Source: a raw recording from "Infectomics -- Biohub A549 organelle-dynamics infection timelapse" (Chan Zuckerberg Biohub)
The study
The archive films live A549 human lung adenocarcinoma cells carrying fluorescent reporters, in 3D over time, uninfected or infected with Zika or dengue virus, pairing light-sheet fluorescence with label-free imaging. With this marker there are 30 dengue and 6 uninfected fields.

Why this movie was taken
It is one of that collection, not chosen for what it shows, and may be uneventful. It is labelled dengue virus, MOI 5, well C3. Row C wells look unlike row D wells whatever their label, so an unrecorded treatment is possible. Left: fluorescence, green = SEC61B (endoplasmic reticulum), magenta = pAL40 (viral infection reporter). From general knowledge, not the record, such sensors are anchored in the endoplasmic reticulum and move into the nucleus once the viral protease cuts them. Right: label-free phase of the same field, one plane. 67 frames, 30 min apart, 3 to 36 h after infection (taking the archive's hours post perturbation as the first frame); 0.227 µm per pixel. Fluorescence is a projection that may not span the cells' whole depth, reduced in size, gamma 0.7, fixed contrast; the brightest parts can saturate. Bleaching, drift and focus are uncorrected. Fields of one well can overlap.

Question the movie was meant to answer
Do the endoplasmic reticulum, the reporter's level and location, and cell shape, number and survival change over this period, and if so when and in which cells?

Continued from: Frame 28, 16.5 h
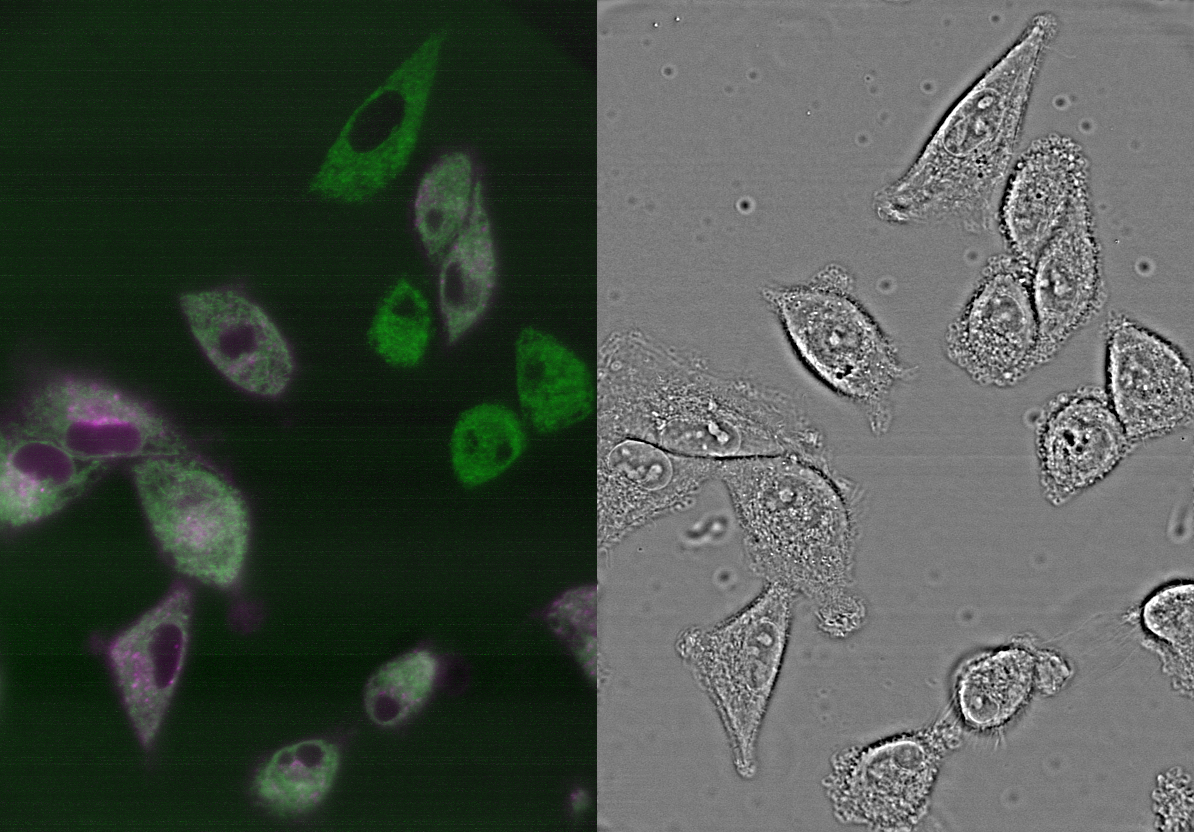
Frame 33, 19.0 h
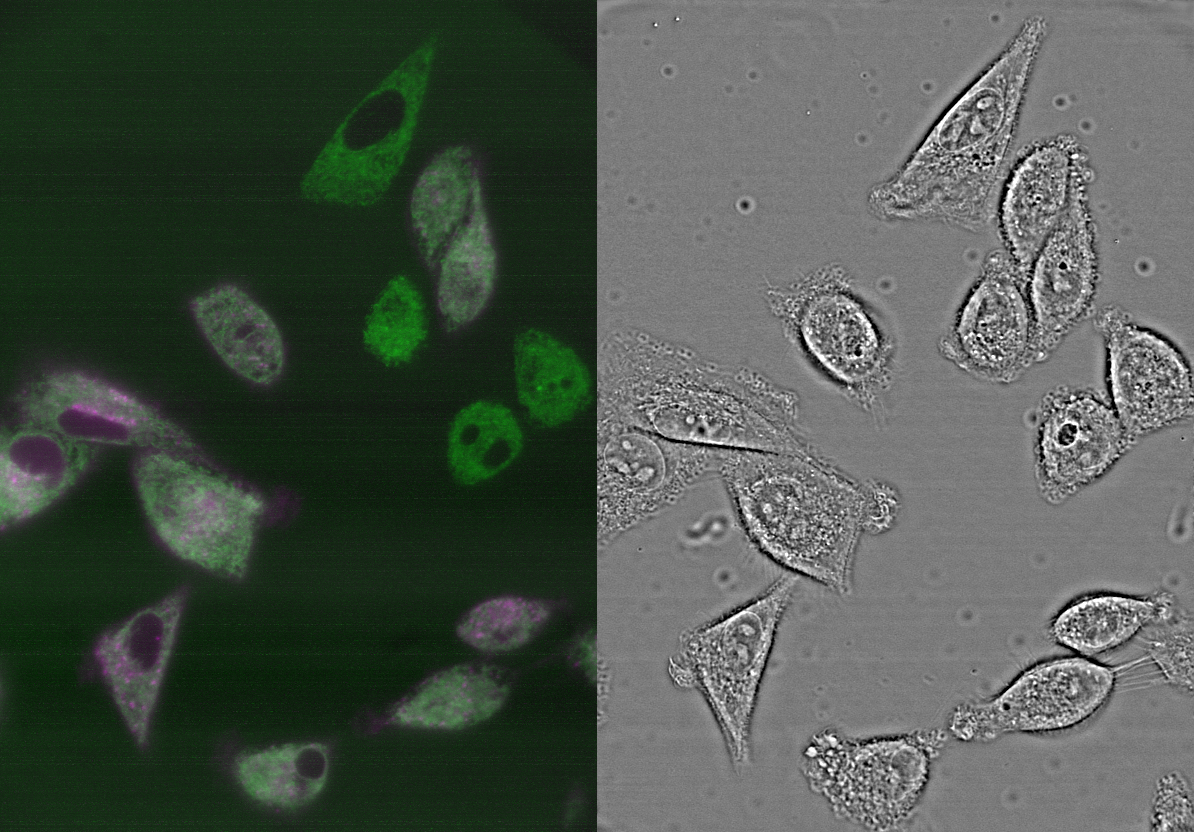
The two mobile lower cells meet and part through repeated repolarisation, not division. The ER-rich cell rounds up by 17.0 h, leaves the bottom cell, and lies beside its pAL40-rich neighbour by 18.0 h. Both elongate by 18.5 h, and by 19.0 h it has reversed, sending a pAL40-containing, SEC61B-poor process back toward the bottom cell. The middle cell likewise replaces its lower process with one at its upper right corner.

In the lower sensor-negative cell, a prominent body in phase now matches one of two distinct SEC61B-free holes. Its granules have probably enlarged or fused into a vacuole; the other hole is probably the nucleus.

The cell facing the cluster rounds over a flat skirt, and ER signal veils its nucleus and several in the upper cluster. Cell thickening fits, though a shifted imaging depth could contribute. The left-edge sisters keep moderate nuclear pAL40 without a sustained rise, so cleavage remains unproven.

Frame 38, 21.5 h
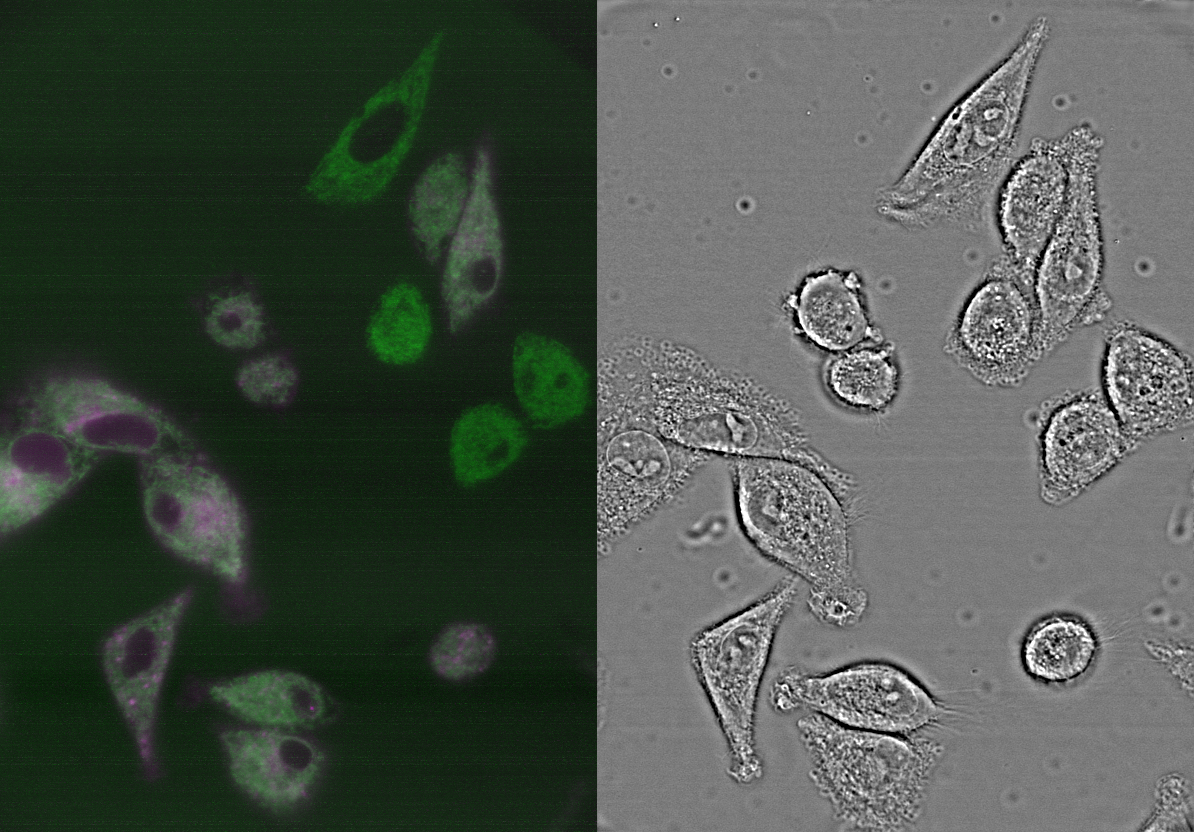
The pAL40-positive cell facing the cluster divides, so the rounding I read as thickening at 19.0 h was probably mitotic entry. It sheds its flat skirt and stands on retraction fibres by 20.0 h, becomes more compact by 21.0 h, and is two blebbing bodies by 21.5 h. SEC61B rings the centre of one, fitting telophase. This cell stayed round longer than the earlier dividers, though one division cannot show a viral delay.

The pAL40-rich mobile cell rounds abruptly after 21.0 h, losing its right-edge contact; recoil or mitosis could explain that. The ER-rich cell rounds, returns to the bottom cell and spreads along it, again led by a pAL40-containing, SEC61B-poor process. The middle cell grows a lower process at 20.0 h, then withdraws its upper-right one.

The sensor-negative cell's second hole closes by 20.0 h as its phase body breaks up or shifts, suggesting a transient vacuole. Nuclear pAL40 shows no sustained rise, so cleavage remains unproven.

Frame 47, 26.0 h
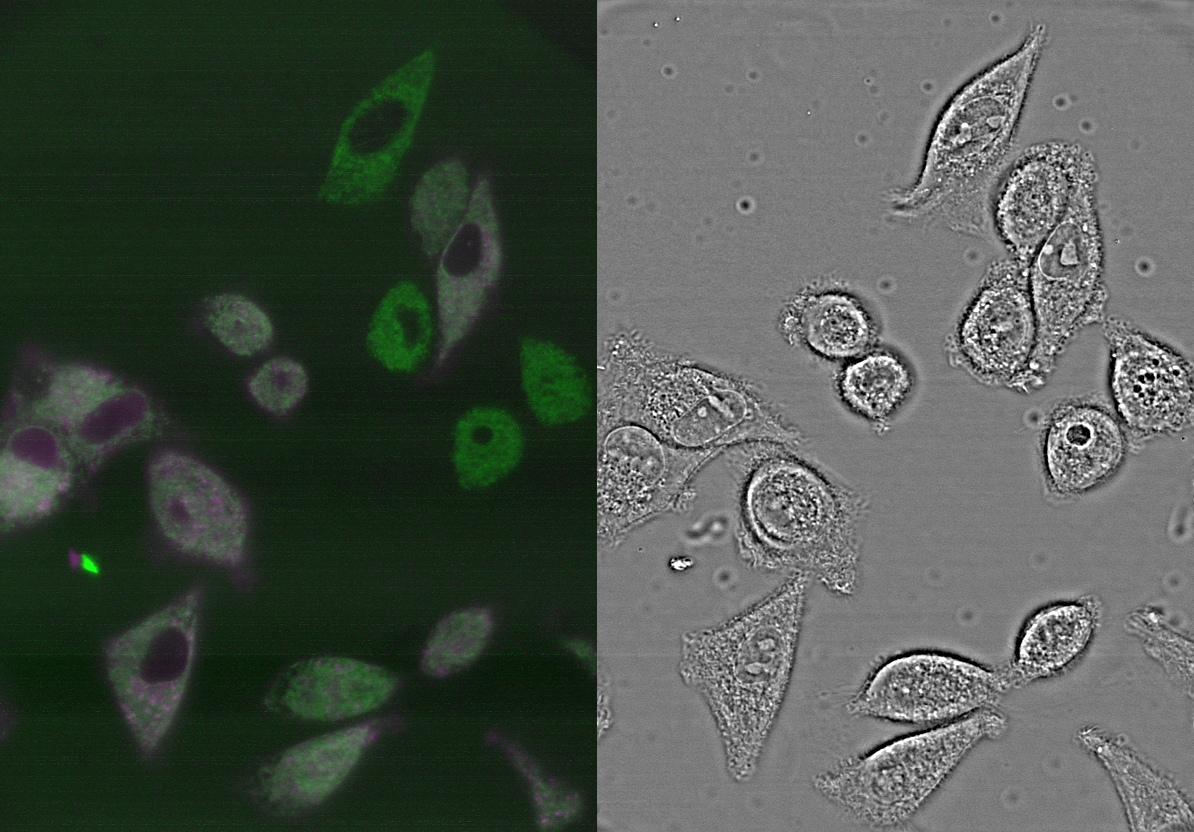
The latest division has finished, but its daughters do not spread. Blebbing stops by 22.0 h, yet at 26.0 h both remain compact and adjacent, whereas earlier daughters were flattening within about an hour. Failed re-adhesion or stress is possible. Uninfected cells in this row that divide late, after about 17 h, also leave daughters that stay compact, so the virus is not needed to explain it. The pAL40-rich mobile cell elongates from 22.0 h without dividing, so its rounding was probably recoil. The ER-rich cell re-polarises toward it, and by 26.0 h their tips meet, with the bottom cell stretching to the same junction. A new cell with prominent pAL40 puncta crawls in at the lower right after 24 h, behind a protrusion containing diffuse pAL40.

The middle cell's pAL40 pool loosens into scattered puncta after 23.0 h, and the left-edge upper sister's crescent also fades, suggesting redistribution of Golgi or endosomal vesicles. Phase now shows one large nuclear outline in the middle cell while SEC61B overlies much of it, which weakens the two-nuclei reading.

By 26.0 h the lower sensor-negative cell has formed a sharp SEC61B-free hole matching a large phase body, and its right-edge partner holds more dark granules, so vacuolation recurs. Nuclear pAL40 still shows no sustained rise.

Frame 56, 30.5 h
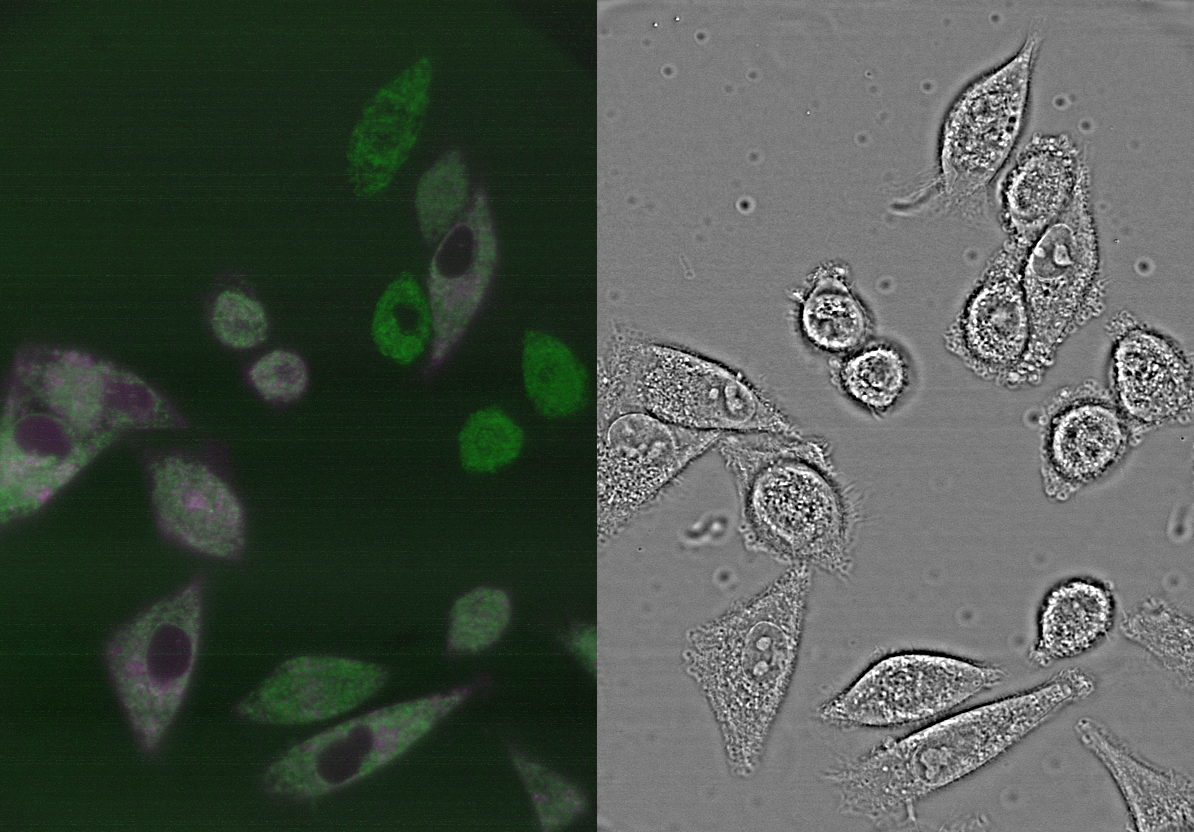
The uppermost sensor-negative cell begins to fail. It narrows on retraction fibres with a clear nucleus until about 28.5 h; from 29.0 h its SEC61B loses its even network and gathers into coarse, bright clumps over a shrinking nuclear space, and by 30.5 h the outline of its nucleus is lost in phase as well. Simple thickening would not make the ER clump like this, so ER fragmentation or dilation from stress is more likely; early mitosis remains possible.

The lower sensor-negative cell resolves its vacuole. The single SEC61B-free hole becomes several compartments by 27.5 h, matching the phase body, and both are gone by 29.0 h as ER closes in, so this was probably dynamic vacuolation that fragmented, shrank or emptied. The cell survives, but stays compact. Its partner also loses most dark granules by 30.5 h.

The bottom cell stretches into a long spindle and its nucleus re-emerges through the ER, whereas the pAL40-rich cell breaks contact and rounds up with surface blebs. The late daughters are still unspread about nine hours after division. The middle cell regathers pAL40 centrally from 27.5 h, as a Golgi-like pool might, and withdraws its blunt, SEC61B-poor process by 30.5 h. Nuclear pAL40 shows no sustained rise, so these changes cannot be tied to infection.

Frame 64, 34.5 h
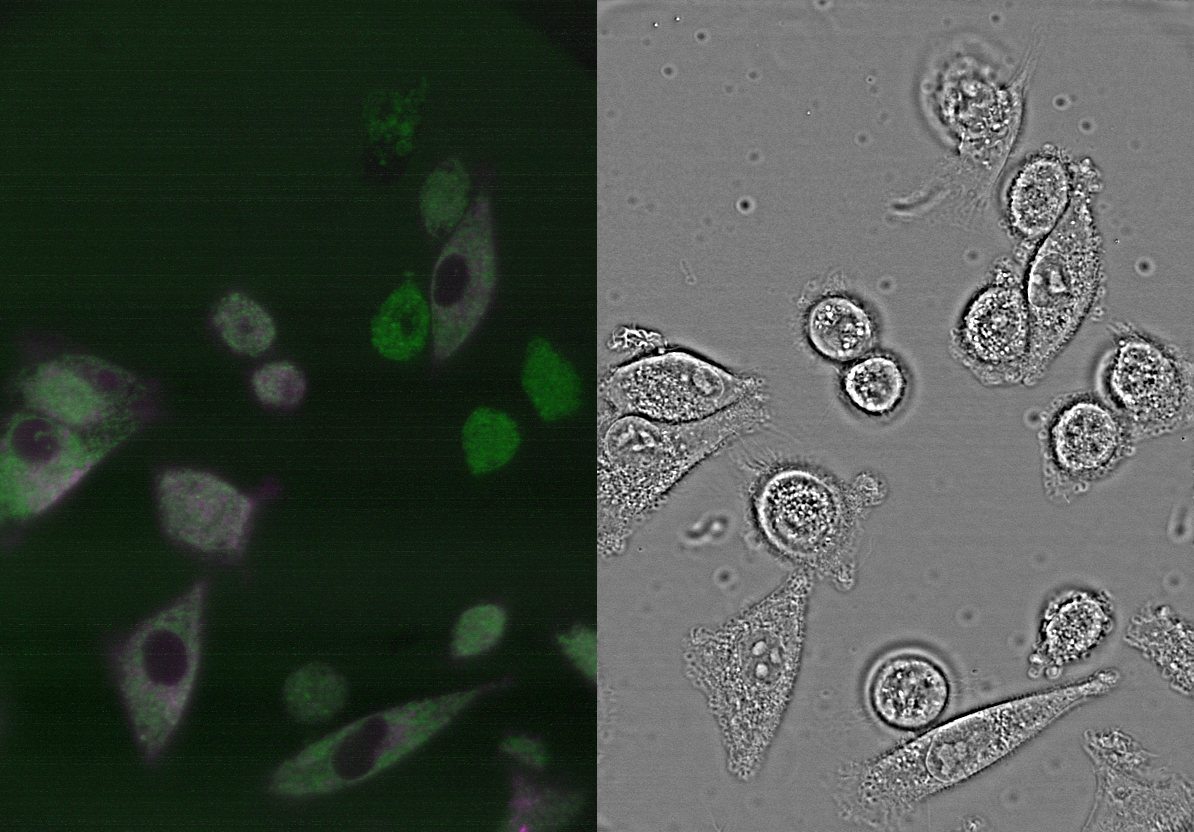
The uppermost sensor-negative cell is collapsing and probably dying. It rounds on its old attachments by 33.0 h; its SEC61B dims and breaks into patches, and by 34.5 h phase shows a swollen, ill-defined body beside its remaining footprint. The loss is specific: its total SEC61B falls by about 60% between 31 and 34.5 h, while the sensor-negative pair nearby loses only about a tenth, so bleaching cannot explain it. Moving out of the imaged depth could contribute, but this looks less like mitotic entry than I allowed at 30.5 h. Without a sensor, its infection cannot be read.

The ER-rich lower cell is still a spindle at 33.0 h but a smooth sphere by 33.5 h. Its SEC61B is diffuse and dimmer, with no clear chromosome zone, so detachment, stress and mitosis all remain possible.

The late daughters stay round about 13 h after division. One briefly reveals an ER-free nucleus, arguing that it had not simply lost its nucleus. The middle cell leaves the left-edge sisters and extends a pAL40-containing, SEC61B-poor process, while SEC61B curls into the lower sister's nucleus, probably an envelope fold. Nuclear pAL40 shows no sustained rise, so the deterioration cannot be attributed to dengue.

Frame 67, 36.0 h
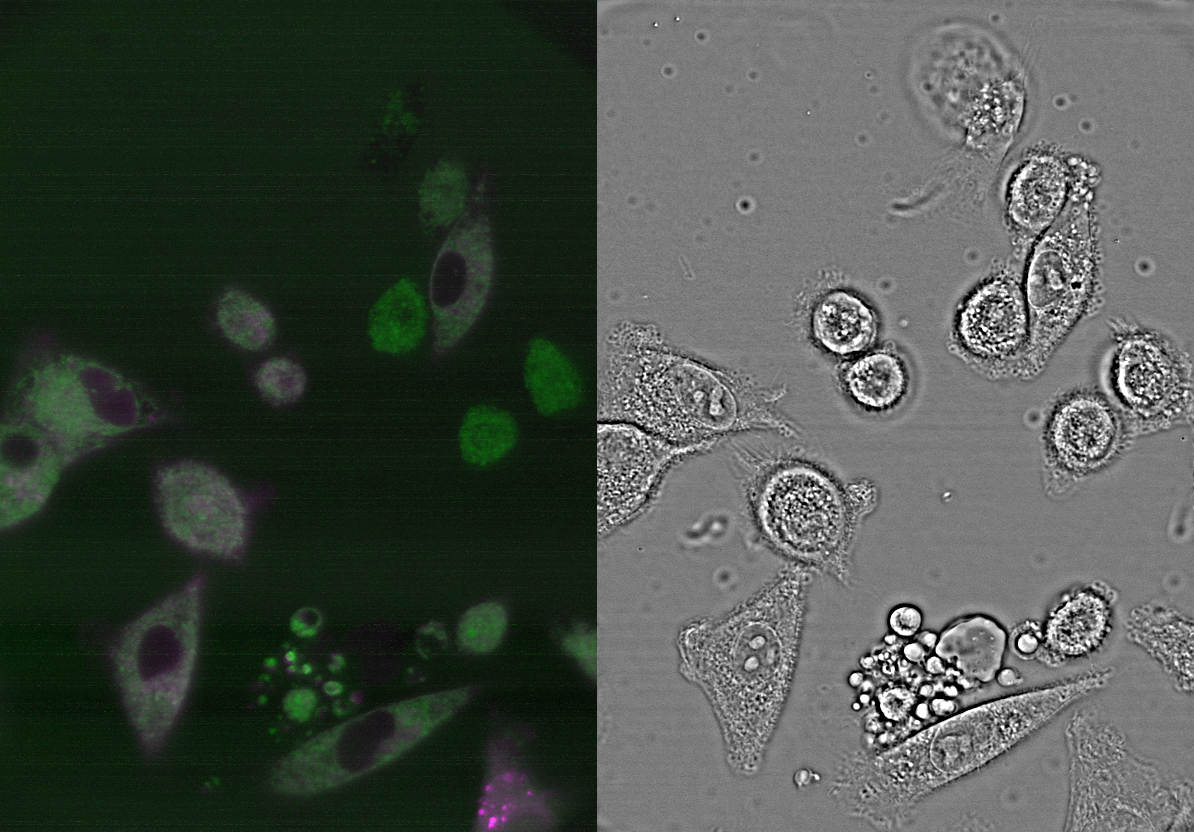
The ER-rich lower cell dies, so its rounding at 34.5 h was the prelude to death rather than mitosis. Within half an hour the sphere breaks into a cluster of blebs. By 36.0 h these look like separate bodies, some filled and some rimmed by SEC61B, as ER is parcelled into them, beside a large, pale, SEC61B-poor bubble. This pattern fits apoptosis, perhaps with late membrane swelling. ER had veiled its nucleus beforehand, so its reporter could not be read well, but no nuclear pAL40 rise was visible. An uninfected cell in this row collapses into very similar SEC61B-filled blebs, so dengue is not needed to explain the death.

The uppermost cell takes a different course: it balloons into a pale, low-contrast body while its SEC61B shrinks to remnants, suggesting lytic death.

Elsewhere cells survive. The left-edge cells part, the upper flattening to expose a lobed nucleus, and the lower loses its intranuclear SEC61B curl, supporting a transient fold. The late daughters remain round. A cell moving in at the bottom edge carries bright pAL40 puncta, but these look vesicular and give no clear sign of nuclear release. Deterioration is therefore late and cell-specific, and infection remains unproven.

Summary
These A549 cells maintain a continuous ER while crawling, dividing and remaking contacts. Dengue would use that ER to make and cut its polyprotein, and pAL40 should report the cutting by moving to the nucleus. At 3 h, SEC61B formed a fine network around intact nuclei; four cells lacked evident pAL40. Three pAL40-positive cells divided between 6 and 7.5 h. Most of their daughters spread quickly, but one pair may have re-fused. Nuclear pAL40 rose briefly after these divisions, then fell. From 9 to 19 h, cells repeatedly pulled apart, recoiled and re-polarised, with ER following the cell body and SEC61B-poor protrusions leading. Several rounding episodes were reversible. By 19 h many cells were thicker, with ER over their nuclei. A fourth division, at 21.5 h, left daughters that stayed round to 36 h. Late damage was selective: in the uppermost sensor-negative cell, SEC61B clumped from about 29 h and the cell ballooned after 33 h, while an ER-rich, pAL40-positive cell rounded by 33.5 h and broke into blebs by 35 h. Other cells remained intact.

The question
Largely. Shape, division and survival changes are clear: mitoses at 6–7.5 and 21.5 h, compaction in many cells by 19 h, and two dying cells at 33–36 h. Divisions add cells, but others enter and leave the field, preventing a clean count. The ER changes from crisp networks (3–11 h) to more diffuse signal in rounded cells (19–36 h), which thickness or focus could explain. Both markers dim strongly, SEC61B in the stationary sensor-negative pair to about a fifth; uninfected fields also dim, so bleaching is likely.

No readable nucleus becomes brighter in pAL40 than its surroundings in a sustained way; the typical nuclear/cytoplasmic ratio stays at 0.4–0.6 throughout, as in uninfected fields of this row. The reporter does work: in a dengue field of well D3 it exceeds 1.2 in most measured nuclei between 8 and 18 h, with the ER drawn into a dense juxtanuclear mass, and a comparable published reporter starts moving at about 8 h [PMC9640912]. Neither change appears here, so there is no sign of productive infection in readable cells, although sensor-negative and ER-veiled cells cannot be judged. A second dengue-labelled field of row C (C4) is equally negative, so an unrecorded treatment or failed infection is possible. Compaction, unspread daughters and blebbing death also occur in uninfected row C fields and cannot be assigned to dengue.

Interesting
1. The 21.5 h daughters remained round for over 14 h, whereas most earlier daughters flattened soon after division. Late daughters in two uninfected fields of well C2 also stayed compact to 36 h, so the failure is shared and does not need virus. Light damage, which in human cells can prolong mitosis and cause blebbing and death [PMC10620154], or a row C treatment could explain it; the cause is unknown. Compare daughter spreading in less-illuminated and row D wells, then stain for focal adhesions.

2. One sensor-negative cell formed and resolved SEC61B-free holes matching phase bodies (15–20 and 26–29 h). These could be endosomal vacuoles or swollen ER lumen; lipid droplets are less likely for the largest. I am fairly confident of the recurrence, not the identity. Test with dextran uptake, LAMP1, a lumenal ER marker and lipid dye.

3. pAL40 repeatedly filled protrusions containing little SEC61B, as it also does in uninfected cells, and nuclear pAL40 rose briefly after mitosis. Some reporter is therefore probably soluble, or at the plasma membrane in the protrusions. Confidence is moderate, and this matters because soluble reporter raises nuclear background without cleavage, most of all in new daughters. Test with fractionation, photobleaching recovery, and an uncleavable sensor or protease inhibitor.

